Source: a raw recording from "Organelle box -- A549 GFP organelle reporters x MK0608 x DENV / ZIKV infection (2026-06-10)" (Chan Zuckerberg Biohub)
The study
Live A549 human lung adenocarcinoma cells carrying one GFP organelle marker and one mCherry virus reporter are filmed in 3D, with or without dengue or Zika virus, and with the antiviral MK-0608 (blocks viral genome replication) or its solvent DMSO.

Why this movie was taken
It is one field of many, from well C2: dengue virus plus DMSO. Companion movies show uninfected and MK-0608-treated wells. Top left: GFP-TOMM20 (mitochondrial outer membrane). Top right: label-free phase, one plane. Bottom left: mCherry pAL40, a dengue infection sensor; from general knowledge, not the record, such sensors are anchored in the endoplasmic reticulum and are designed to enter the nucleus once cut by the viral protease. Bottom right: merge, GFP green, mCherry magenta. Spinning-disk confocal, 0.352 µm per pixel; 4 frames at 0, 6, 12 and 18 h after the first. Filming began a few hours after virus addition; exact delay and dose are not given. GFP is a maximum projection that may miss part of the cell depth. Contrast is fixed, with gamma 0.7; bright parts can saturate. Bleaching, drift and focus are uncorrected. Cells may move, divide or detach unseen between frames.

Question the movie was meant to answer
In the dengue-exposed, vehicle-treated well, do sensor location and brightness, mitochondrial arrangement, or cell number and shape change over 18 h, and if so in which cells and when?

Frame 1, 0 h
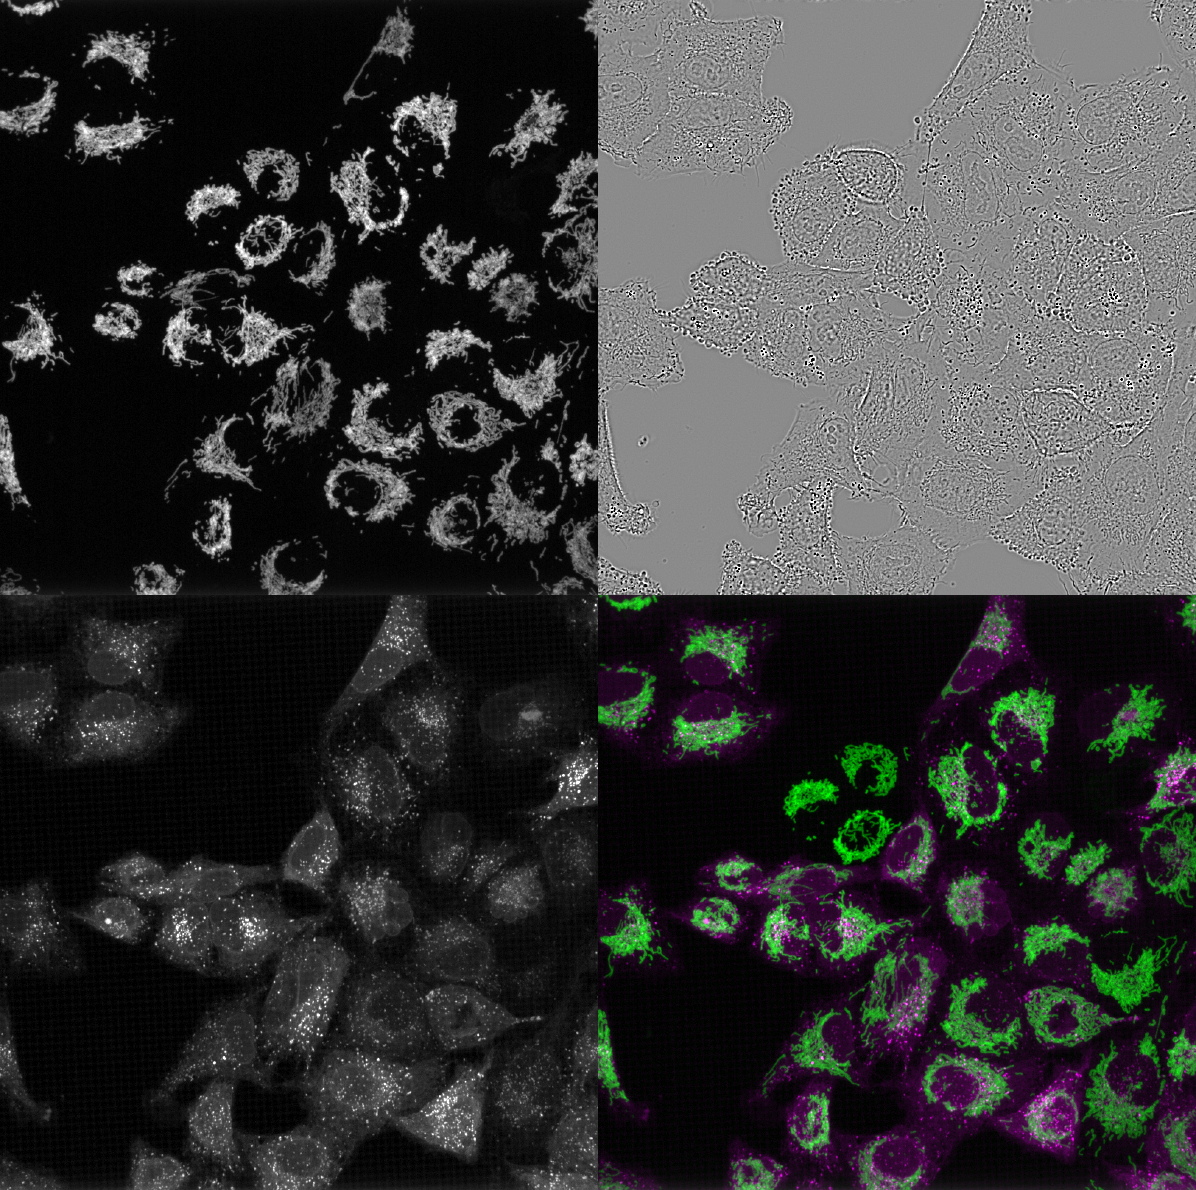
These A549 lung carcinoma cells are potential hosts for dengue, whose RNA genome is translated at the endoplasmic reticulum (ER) into one polyprotein that host proteases and the viral NS2B-NS3 protease cut apart. The sensor is designed to exploit that cut: an intact reporter should stay on the ER, while a cleaved one should move into the nucleus. DMSO leaves viral replication unblocked, so the movie can test whether that shift occurs and whether mitochondria change with it. In other work, dengue has been reported both to elongate and to fragment mitochondria.

At this first time point most cells look healthy: they are flat and attached, in a patchy sheet with bare substrate still to grow into. TOMM20 outlines dense tubular networks around the nucleus, often gathered into a crescent on one side, with no widespread fragmentation.

Sensor level varies from cell to cell, and a cluster of three cells has mitochondrial label but almost no sensor, so those cells cannot report infection. Elsewhere the sensor is diffuse with bright perinuclear puncta, probably mCherry held in lysosomes or aggregates. Several nuclei already carry a modest, even signal. This could be leaky or free reporter, overlying cytoplasm or early cleavage, so only a later rise above this baseline would suggest protease activity.

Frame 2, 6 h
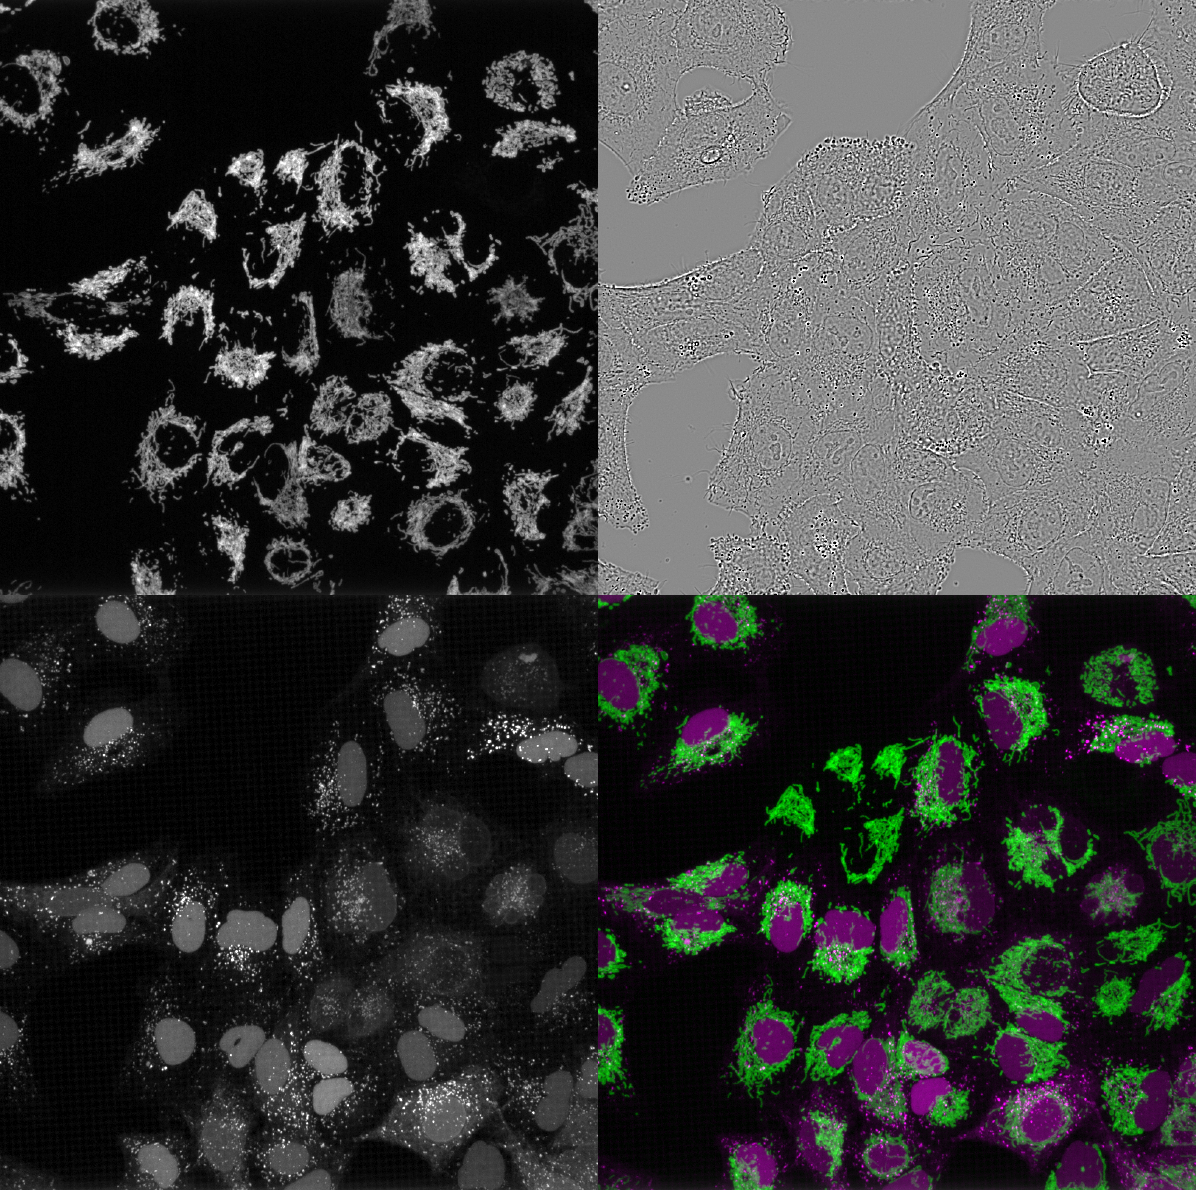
Dengue protease has probably become active in most sensor-expressing cells during these six hours. Their nuclei now stand out as smooth, bright ovals, about three times brighter in two cells that can be followed, while mCherry over the mitochondria-rich cytoplasm has fallen by about 40% across the field. The reporter has therefore moved rather than simply being made in larger amounts. Uninfected wells show neither change, and dengue wells given MK-0608 show little of it at this time, so the shift fits NS2B-NS3 cleavage supported by viral replication. In another dengue reporter with this design, nuclear signal began about 8 h after infection (PMC9640912).

The puncta remain beside the filled nuclei, as expected if that mCherry sits in lysosomes or aggregates and cannot be released.

The response is uneven. Several cells right of centre, and a rounded one near the upper right, keep diffuse sensor and weak nuclei; the brightest cell near the lower edge has a filling nucleus but still much cytoplasmic sensor. They are probably uninfected or at an earlier stage. The sensor-poor group still cannot report, but it has grown from three cells to four: the rounded one at 0 h has probably divided.

TOMM20 networks remain largely tubular in cells with filled nuclei, with some short pieces but no consistent difference from non-responders. Most cells stay flat and attached, so sensor relocation precedes any obvious mitochondrial collapse or cell loss.

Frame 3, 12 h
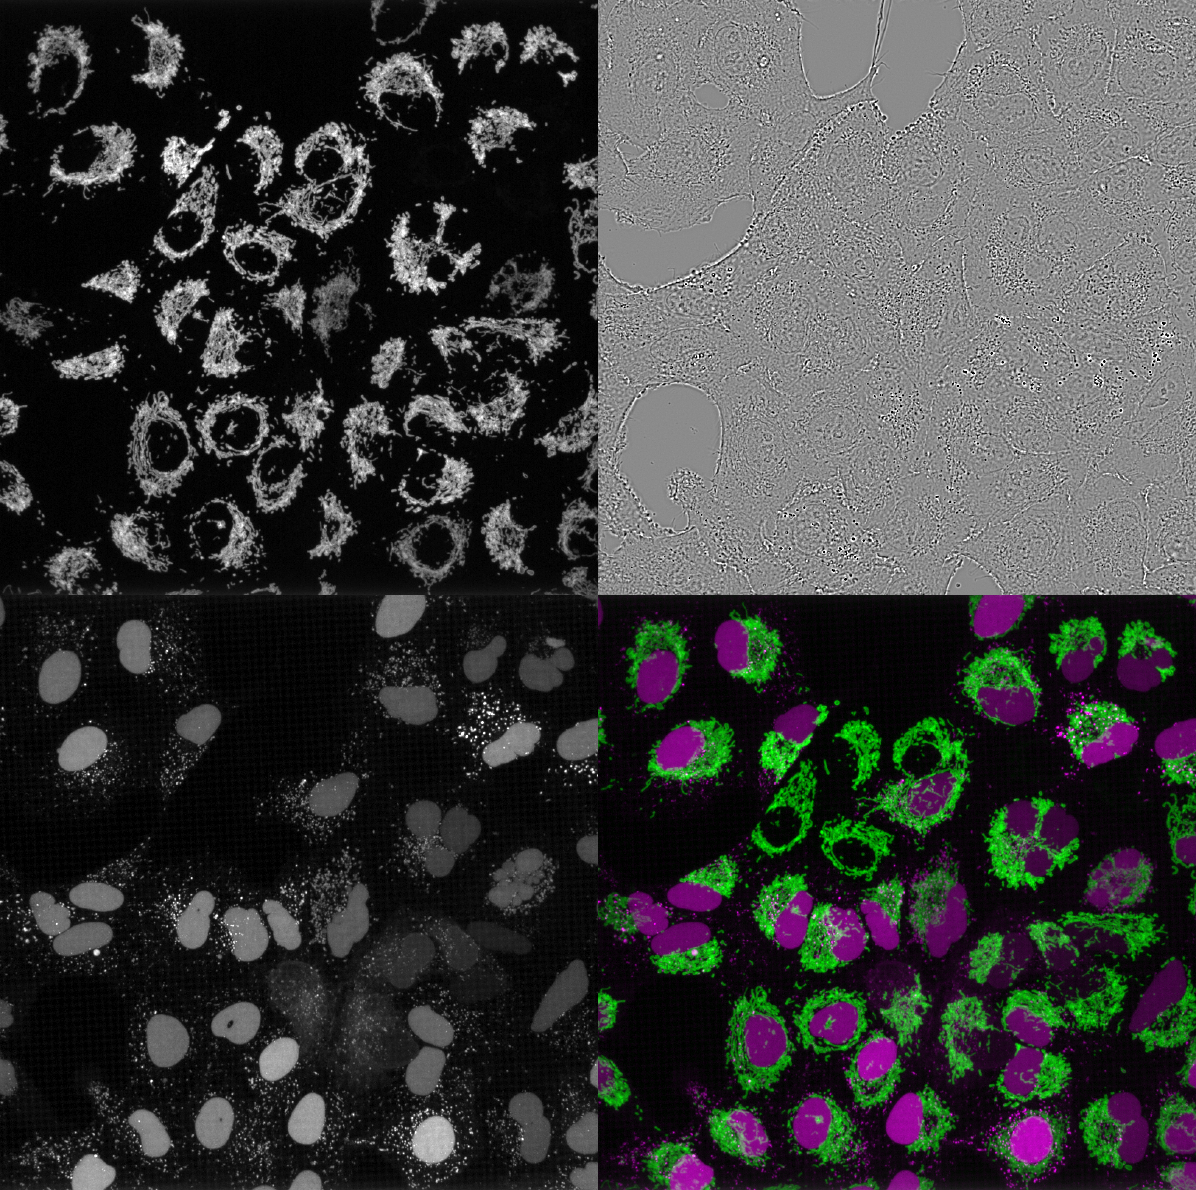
The sensor response is spreading to later cells, probably because dengue protease reaches a cleaving level at different times. At least three laggards right of centre now hold mCherry in their nuclei with far less cytoplasmic haze: a faintly TOMM20-labelled cell and two with multilobed nuclei. The larger lobed nucleus already indented its mitochondrial network at 6 h, so that shape probably came before the sensor shift. The brightest cell near the lower edge has finished converting: its cytoplasm has cleared and its nucleus is nearly three times brighter. A few neighbours keep diffuse sensor, and the sensor-poor group remains silent. Uninfected wells still show no such shift, and MK-0608-treated dengue wells are only beginning it, so virus-independent release is an unlikely explanation.

The rounded cell near the upper right has probably divided: two flat cells now lie there, one still carrying the parent's bright inclusion. Both have nuclear sensor although the parent did not, so release came around or after division. The daughter with the inclusion has a multilobed nucleus.

Mitochondria look chunkier in some cells, including sensor-poor ones, but across the field tubule width and the share of short pieces barely change, so there is no general fragmentation and no clear link to sensor cleavage. The cells have spread or migrated into the gaps, leaving about 6% of the substrate bare, and the sheet still shows no obvious virus-induced death.

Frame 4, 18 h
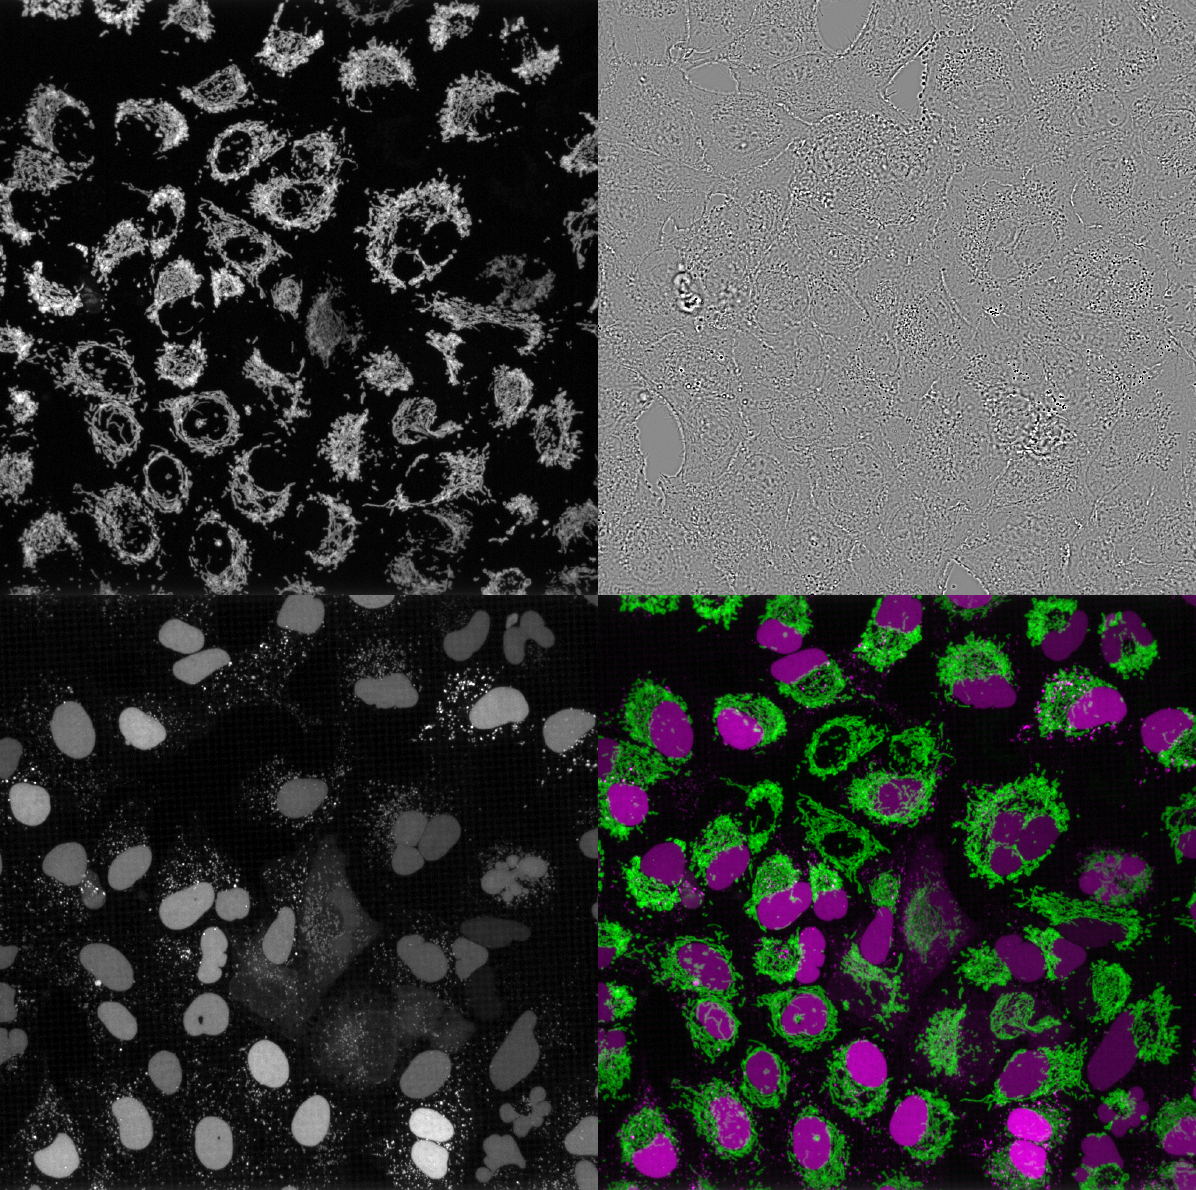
Most sensor-expressing cells keep mCherry in their nuclei, and conversion is now slow. Right of centre, two faint nuclei have about doubled in brightness, while about three neighbours still hold the sensor in a perinuclear, ER-like haze. Those cells probably have little or no protease activity.

One converted cell appears to have reversed. The faintly TOMM20-labelled cell had a bright, indented nucleus at 12 h; now mCherry fills its spread cytoplasm and its nucleus is about half as bright. Because the nucleus keeps its shape and total signal has not fallen, the reporter probably leaked out rather than being destroyed. Loss of the nuclear barrier or import is one explanation; dengue protease damages nuclear pore proteins in other cells (PMC7354628), but nothing here reports that.

Sensor release has not stopped growth. The brightest cell near the lower edge has probably divided, leaving two closely paired, equally bright nuclei, and less than 1% of the substrate is bare. Beside it, a bilobed nucleus has been replaced by two multilobed ones, each with its own small mitochondrial group, perhaps a faulty division that need not be viral.

A refractile, blebbed body at the left holds a shrunken mCherry mass and hazy TOMM20. It is probably the dying remains of a faintly labelled, converted cell seen nearby at 12 h and now missing. One non-converting cell has a roughened surface and whorled mitochondria, and may be rounding. Loss is not widespread, and TOMM20 tubules elsewhere remain long.

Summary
Dengue translates its genome at the ER into a polyprotein, cut partly by the viral NS2B-NS3 protease. The sensor is thought to borrow that cut: ER-held mCherry is freed and collects in the nucleus. At 0 h most cells carried diffuse sensor and puncta, with a modest nuclear signal like that in uninfected wells. By 6 h most sensor-expressing cells had smooth, bright nuclei and less cytoplasmic haze, so existing reporter had relocated. At 12 h most laggards right of centre, a divided upper-right cell and the brightest lower-edge cell followed. At 18 h about three neighbouring cells kept an ER-like haze, and one converted cell had apparently let its mCherry back into the cytoplasm. Puncta persisted, probably a lysosomal or aggregated pool that cleavage cannot release. TOMM20 networks stayed largely tubular. Meanwhile cells spread, probably divided and closed most gaps, including the sensor-poor group, which grew from three to four; one converted cell probably died by 18 h. Sensor release therefore came without general mitochondrial collapse or cell loss.

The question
Largely answered for the sensor. Its location changes mostly between 0 and 6 h, with later converts at 12 and 18 h. Over mitochondria-rich cytoplasm, median mCherry falls to about a quarter of its starting level by 18 h while nuclei brighten; brightness differences between nuclei probably reflect expression. Another field of the same well behaves alike, two uninfected fields do not convert, and two MK-0608 fields convert mainly at 12 to 18 h. The relocation therefore depends on dengue exposure and is delayed, not abolished, by the antiviral, though few wells were compared and the uninfected ones were denser. Tubule width and the share of short mitochondrial pieces stay nearly constant, though four projections would miss brief or subtle remodelling. Bare substrate falls from about a fifth of the field to under 1% without widespread rounding or loss; migration also contributes. The sensor-poor cells could be infected unseen.

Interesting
1. One converted cell appears to lose nuclear mCherry between 12 and 18 h while its nucleus keeps its indented shape and total signal does not fall. The nuclear barrier or import may have failed. Identity rests on its faint TOMM20 label, so confidence is moderate. Film every few minutes with a separate nuclear-import reporter and stain nucleoporins. It also means diffuse sensor late on need not mean uninfected.

2. Several cells have multilobed nuclei, one in a probable daughter at 12 h and two replacing a bilobed nucleus at 18 h. Lobed or multinucleate cells also occur in uninfected wells, so a virus is not required. I am confident of the shape, not the cause. Count them in matched wells and film histone and lamin markers.

3. Sensor-positive cells probably still divide: one bright nucleus at 12 h is replaced by an equally bright pair at 18 h. Daughters might inherit released mCherry, so a positive nucleus need not mean its own new infection. Confidence is moderate, because mitosis was missed. Film faster and stain daughters for viral RNA.

